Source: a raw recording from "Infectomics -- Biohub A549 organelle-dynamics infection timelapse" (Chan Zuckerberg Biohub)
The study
Live A549 human lung adenocarcinoma cells carrying a fluorescent organelle reporter were imaged over time on Mantis, a label-free and light-sheet fluorescence microscope, uninfected or with Zika or dengue virus.

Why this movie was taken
It is one of 12 dengue fields (MOI 5, wells B2 and C4) in a collection following organelles during infection; uninfected and Zika fields were also filmed. It was not chosen for what it shows and may be uneventful. Top: fluorescence, green = SEC61B (endoplasmic reticulum), magenta = mCherry viral infection sensor. From general knowledge, not the record, such sensors are anchored in the ER and enter the nucleus once cut by the viral protease. Bottom: label-free phase of the same field, one plane. 50 frames, 30 min apart, 4 to 28.5 h after infection (taking the archive's time as that of the first frame); virus was added before filming. 0.170 µm per pixel. Frame 44 is empty (black). Fluorescence is a projection that may not span the whole cell depth; gamma 0.7, fixed contrast, bright parts can saturate. Bleaching, drift and focus are uncorrected. Fields of one well may overlap.

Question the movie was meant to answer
Do the ER, the sensor's location and the cells' appearance change over time after dengue virus is added, and if so when and in which cells?

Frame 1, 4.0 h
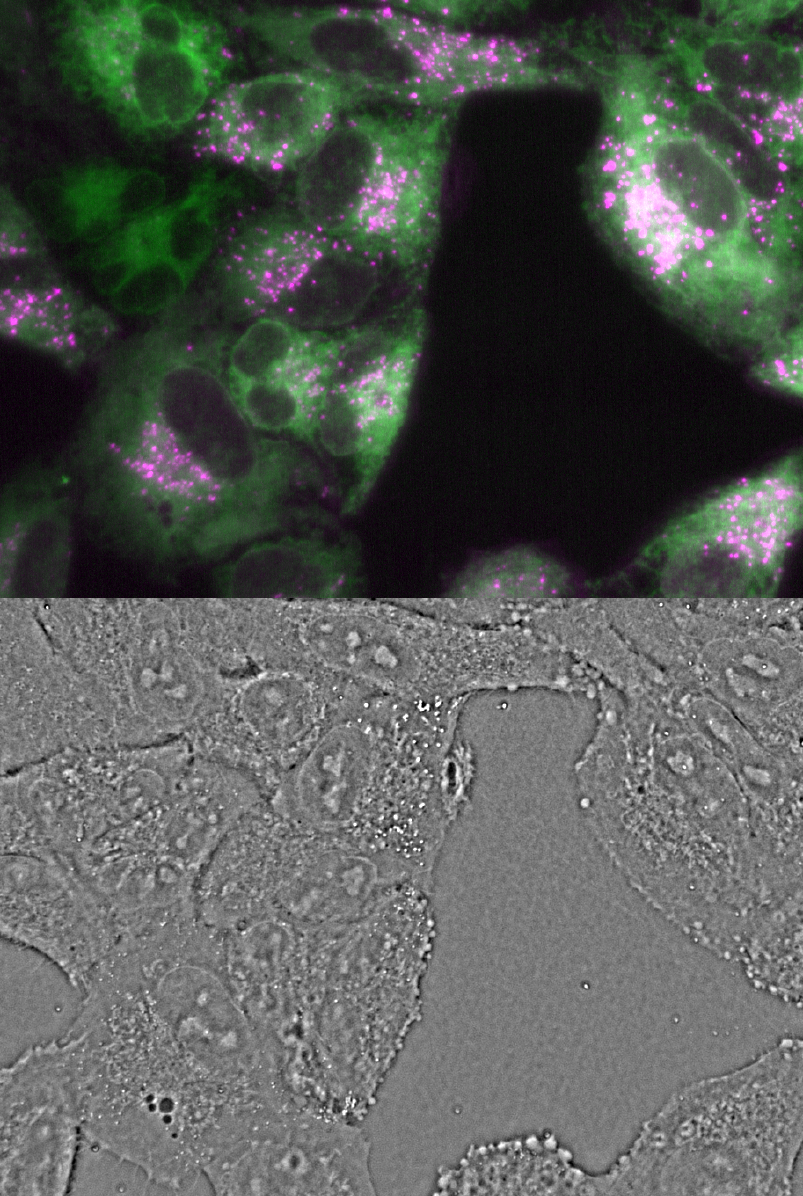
These A549 lung carcinoma cells share an incomplete epithelial sheet bordering a cell-free gap. SEC61B belongs to the channel that passes newly made proteins into the ER, so it marks the membrane dengue depends on. In other work, the viral genome is translated there into a polyprotein, cut by host proteases and viral NS2B-NS3, and copied in invaginations of the ER membrane. The experiment asks whether that takeover reshapes the ER, and whether protease activity sends mCherry into the nucleus.

At 4 h the cells show no clear sign of it. SEC61B fills the cytoplasm, densest beside the nucleus and thinning to a fine mesh at the edges, and outlines nuclear envelopes. Nuclei are low in mCherry, so the sensor reports no evident cleavage, as expected while virus is probably still entering and beginning translation. Much of the mCherry sits in juxtanuclear puncta rather than following the ER; these are probably lysosomes, where mCherry resists degradation, and need not reflect infection. One cell beside the gap is packed with them, whereas a SEC61B-positive group on the opposite side has almost none and may be unable to report infection.

Phase shows spread cells with distinct nucleoli; granules in one cell and small blebs along free edges are baseline features here.

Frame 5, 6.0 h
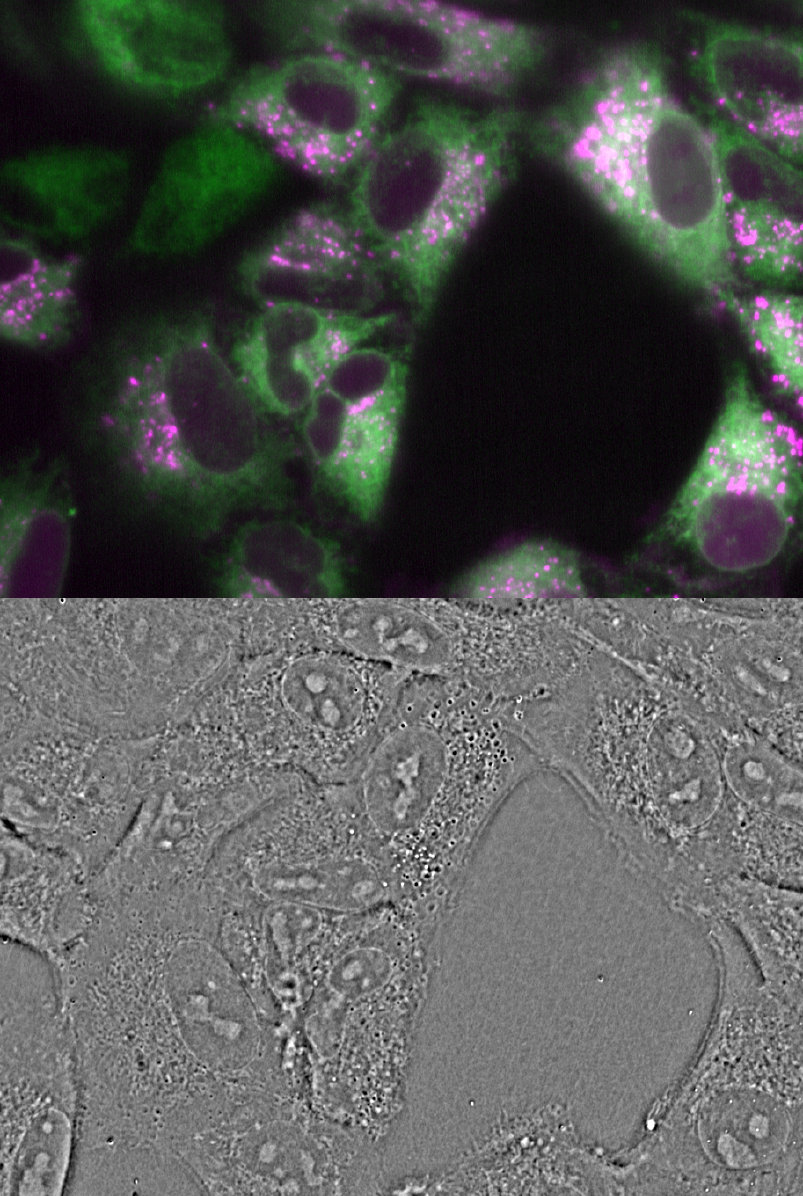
The cells bordering the gap are spreading and closing its narrow corners, ordinary epithelial motility rather than evident infection. By about 5 h cells from opposite sides meet across the gap's narrow end, and by 6 h its side corner is bridged too. Phase shows the new margin as a thin, smooth rim with little SEC61B behind it, as expected if actin-driven lamellae lead and the ER follows. Most edge blebs have subsided, so they were transient rather than a stable baseline feature, perhaps a sign of cells still settling.

The cell packed with mCherry puncta narrows and its nucleus turns, yet the puncta stay clustered beside it, consistent with lysosomes held near the microtubule-organising centre. Nuclei carry only a faint mCherry haze, slightly plainer in one cell across the gap but still well below its puncta, so protease cleavage is not established. SEC61B keeps its perinuclear density and peripheral mesh; the lost nuclear outlines in the mCherry-poor group probably reflect focus.

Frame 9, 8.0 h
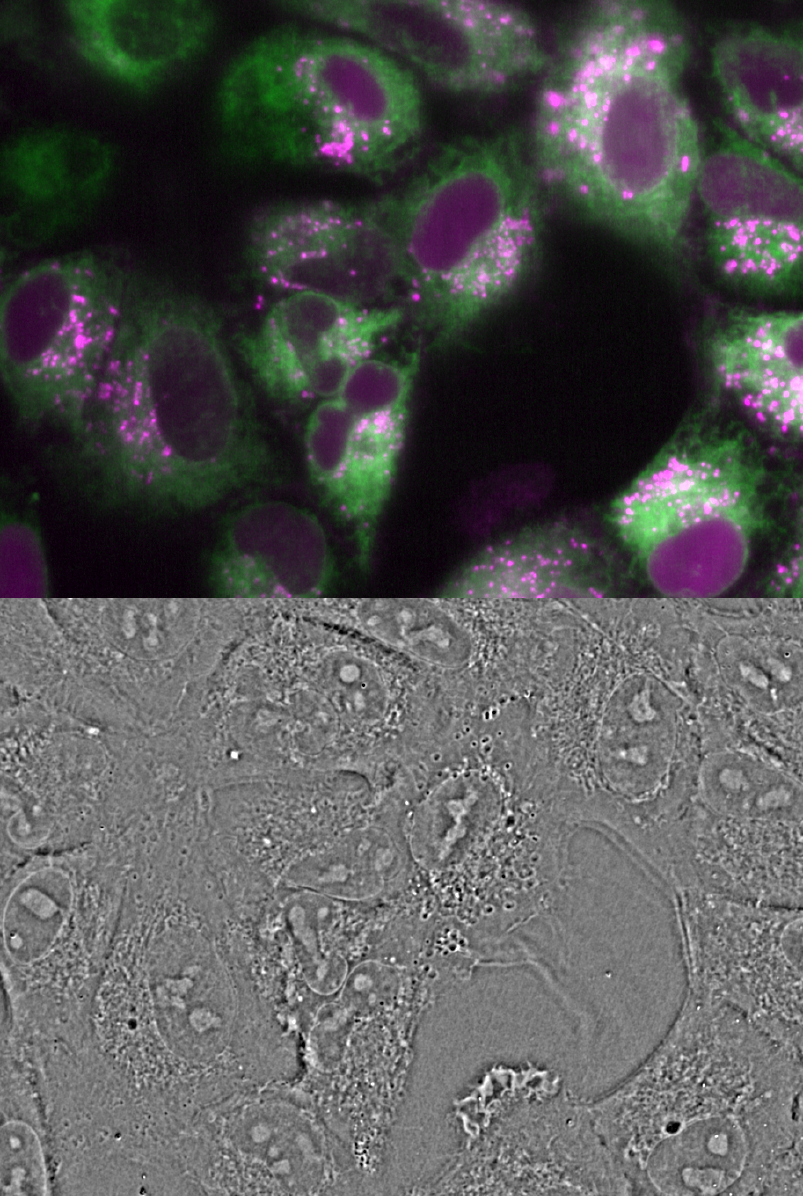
The gap is closing through bursts of membrane ruffling rather than a steady advance. The granule-rich cell on its flank throws out a ruffle at 6.5-7 h and then flattens into a broad, thin lamella, while the cell opposite pushes out its own crumpled ruffle by 8 h. SEC61B stays out of both, so actin is probably driving them ahead of the ER. The flank cell's granules look dark where dense nucleoli look bright; they may be fluid-filled macropinosomes formed by ruffling.

Faint mCherry fills the 8 h ruffle without SEC61B, but ruffles of uninfected cells show a similar faint signal, so it is no sign of cleavage. Nuclear mCherry is now climbing in particular cells: between 6 and 8 h it nearly doubles in both the flank cell and the cell across the gap, while a large neighbour stays flat. Focus would affect them together, so protease cleavage is beginning to be the better explanation. In other work a similar ER-tethered reporter began entering nuclei about 8 h after dengue infection [PMC9640912]. The ER shows no infection-specific remodelling, and one mCherry-poor cell now abuts or overlaps its puncta-bearing neighbour.

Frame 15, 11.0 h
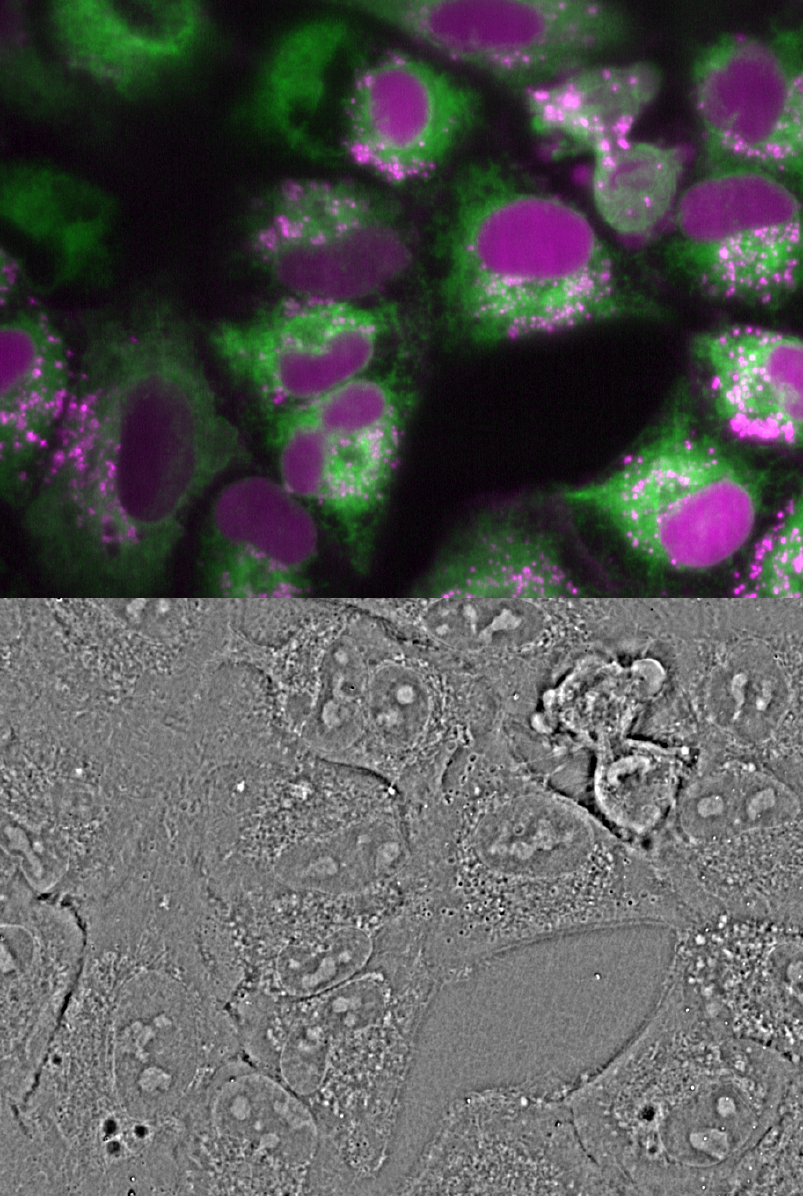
Several cells are now steadily accumulating nuclear mCherry, most strongly the flank cell and the one across the gap, where it has more than doubled since 8 h. The large neighbour stays dim, so focus does not explain it. NS2B-NS3 cleavage of the ER-held sensor is the likely cause: nuclei of uninfected cells imaged in the same way stay dark over the same hours, which argues against a free mCherry pool that simply grows with time.

The puncta-packed cell beside the flank cell enters mitosis. Its nucleus brightens until 10 h, then at 10.5 h loses mCherry as diffuse signal fills the cytoplasm and nucleoli fade in phase, as expected when the nuclear envelope breaks down and releases soluble mCherry. By 11 h it has become two joined, rounded bodies with blebbing surfaces, probably daughters in cytokinesis, since daughter cells often bleb as they separate; death is the less likely alternative.

The flank cell's SEC61B network now extends into its lamella, and its dark granules dwindle, fitting transient macropinosomes. The opposite cell ruffles again at 10.5 h, so the gap shrinks but stays open.

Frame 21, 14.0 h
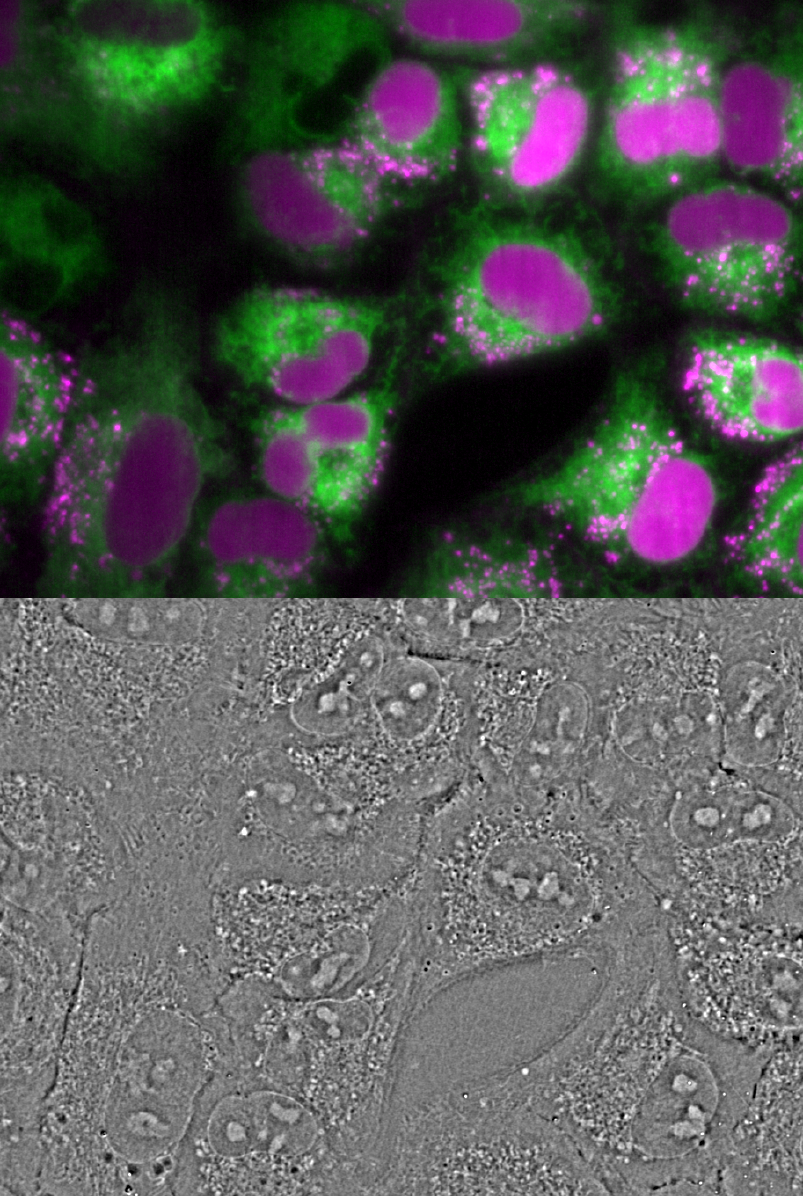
The puncta-packed cell completes its division. By 11.5 h both daughters have bright mCherry nuclei; they then move apart and flatten, regaining granular cytoplasm, visible nucleoli and a SEC61B-rich ER beside each nucleus.

Refilling within 30 min suggests that a soluble mCherry pool dispersed at mitosis and was reimported once new envelopes formed. Uninfected cells that divide do not do this: their daughters' nuclei stay dark while mCherry remains in puncta and ER. The importable pool is therefore probably sensor already cut before division. The daughters now have among the brightest nuclei, but compact nuclei could concentrate existing mCherry, so this need not mean fresh NS2B-NS3 cleavage.

Elsewhere, accumulation is slowing where it began early: nuclear mCherry gains only about a fifth between 11 and 14 h in both the flank cell and the cell across the gap. The once-dim large neighbour now begins its own rise, by about two thirds from a low start, as if its infection lags. The flank cell's SEC61B gathers into a dense patch against its indented nucleus, possibly early remodelling but equally a change of cell shape. Cells continue to narrow the gap.

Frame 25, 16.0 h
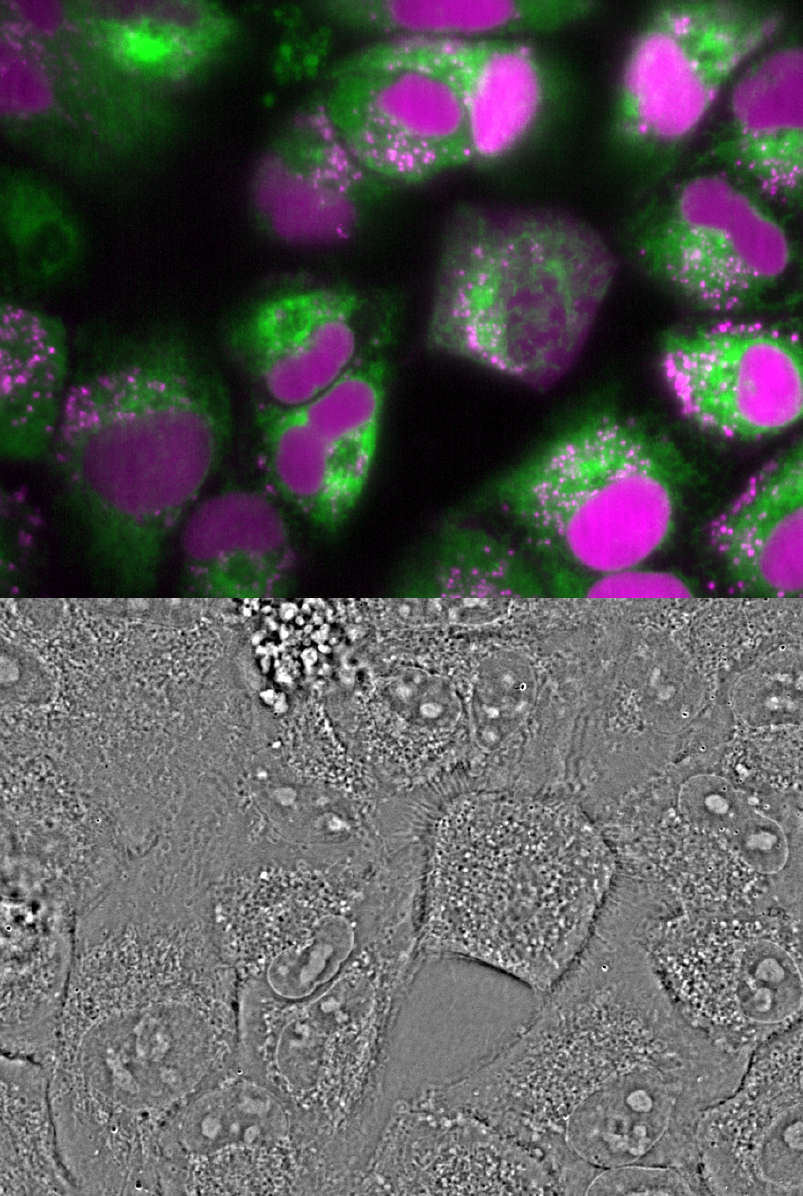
A cell on the gap's margin is entering mitosis. Its nucleus is intact at 15.5 h, but by 16 h mCherry has spread through the cytoplasm and the nuclear outline and nucleoli have gone. Dark patches in the old nuclear area are probably condensed chromosomes excluding mCherry. The cell has drawn in, leaving fine retraction fibres on its neighbours' side. This second dispersal supports a soluble mCherry pool, and its nuclear loss says nothing against sensor cleavage.

A mCherry-poor cell, by contrast, probably dies by apoptosis. At 14.5 h its nucleus is still intact and elongated, with only a few blebs along a nearby cell edge; by 15 h it is a cluster of rounded bodies and it keeps fragmenting without forming daughters. SEC61B persists in some fragments. With almost no sensor, it cannot show whether infection was responsible.

Nuclear mCherry stays high in the cell across the gap. Near the dying cell, another's SEC61B condenses into an intense patch beside its nucleus. Patches this concentrated are commoner in the dengue fields than in uninfected ones, and in other work flaviviruses gather ER into dense perinuclear replication compartments [PMC10754076], so viral remodelling is plausible, though contraction or focus could contribute.

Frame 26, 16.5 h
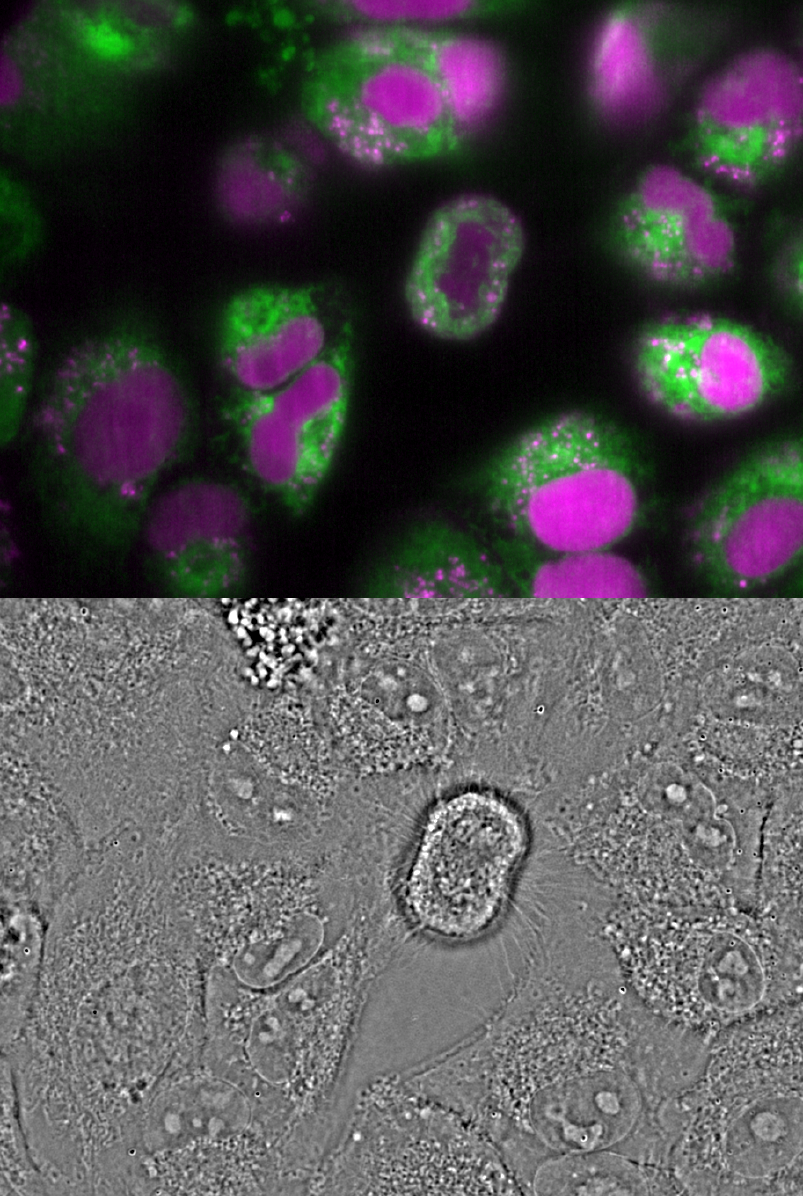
The cell on the gap's margin has rounded up into mitosis, confirming the reading at 16 h. In 30 min it pulls its spread edges into a compact oval, leaving retraction fibres that radiate to its former footprint and will probably guide respreading. SEC61B now forms a thick cortical shell around an elongated, ER-poor core, as expected when the spindle and chromosomes keep ER membranes out. Diffuse mCherry still fills that core, further evidence that part of it is soluble rather than ER-anchored. Its puncta, formerly gathered to one side of the nucleus, now lie around the shell, probably because the interphase microtubule array that clustered them has become a spindle. The oval shape and a shallow dent on one side could mean early anaphase, but chromosomes are not resolved, so metaphase is equally possible.

Elsewhere nuclear mCherry shows no convincing change; the fainter, softer ER in several cells fits a focus shift. The apoptotic fragments persist.

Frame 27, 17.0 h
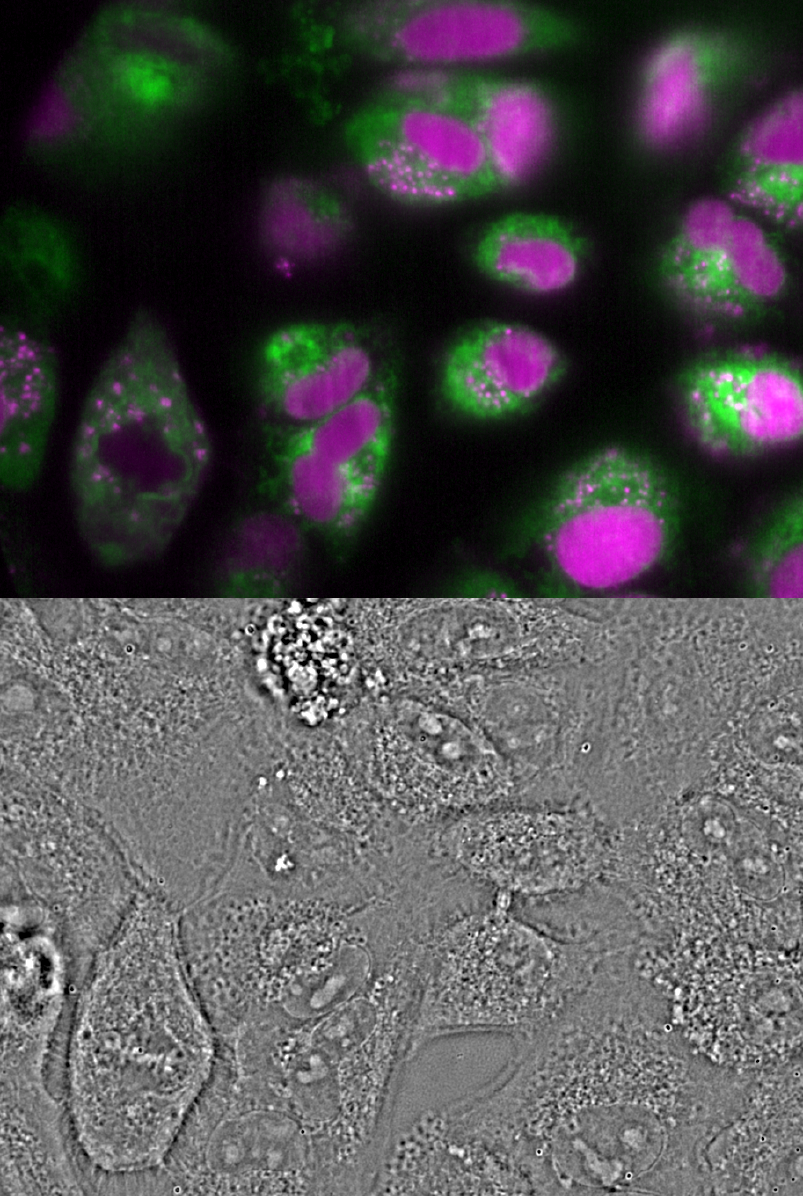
The cell on the gap's margin has divided, and its daughters are in late cytokinesis. A narrow bridge with a dense central body, probably the midbody, still joins them. They separated along the parent's long axis, so its shallow dent at 16.5 h was probably an early cleavage furrow, favouring anaphase over metaphase. Both daughters already have mCherry-filled nuclei, one curved, with SEC61B packed alongside. This repeats the rapid refilling after the earlier division, again fitting reimport of a soluble pool rather than new NS2B-NS3 cleavage. One daughter shows most of the puncta, suggesting uneven inheritance, though focus could hide some.

The large, once-dim neighbour has now entered mitosis. Its nuclear mCherry and nucleoli have gone, its puncta have scattered and its edges are drawing in. A ragged central bar in phase is probably chromosomes congressing toward a metaphase plate, within a zone poor in SEC61B. These cells therefore still cycle, whether or not they are infected.

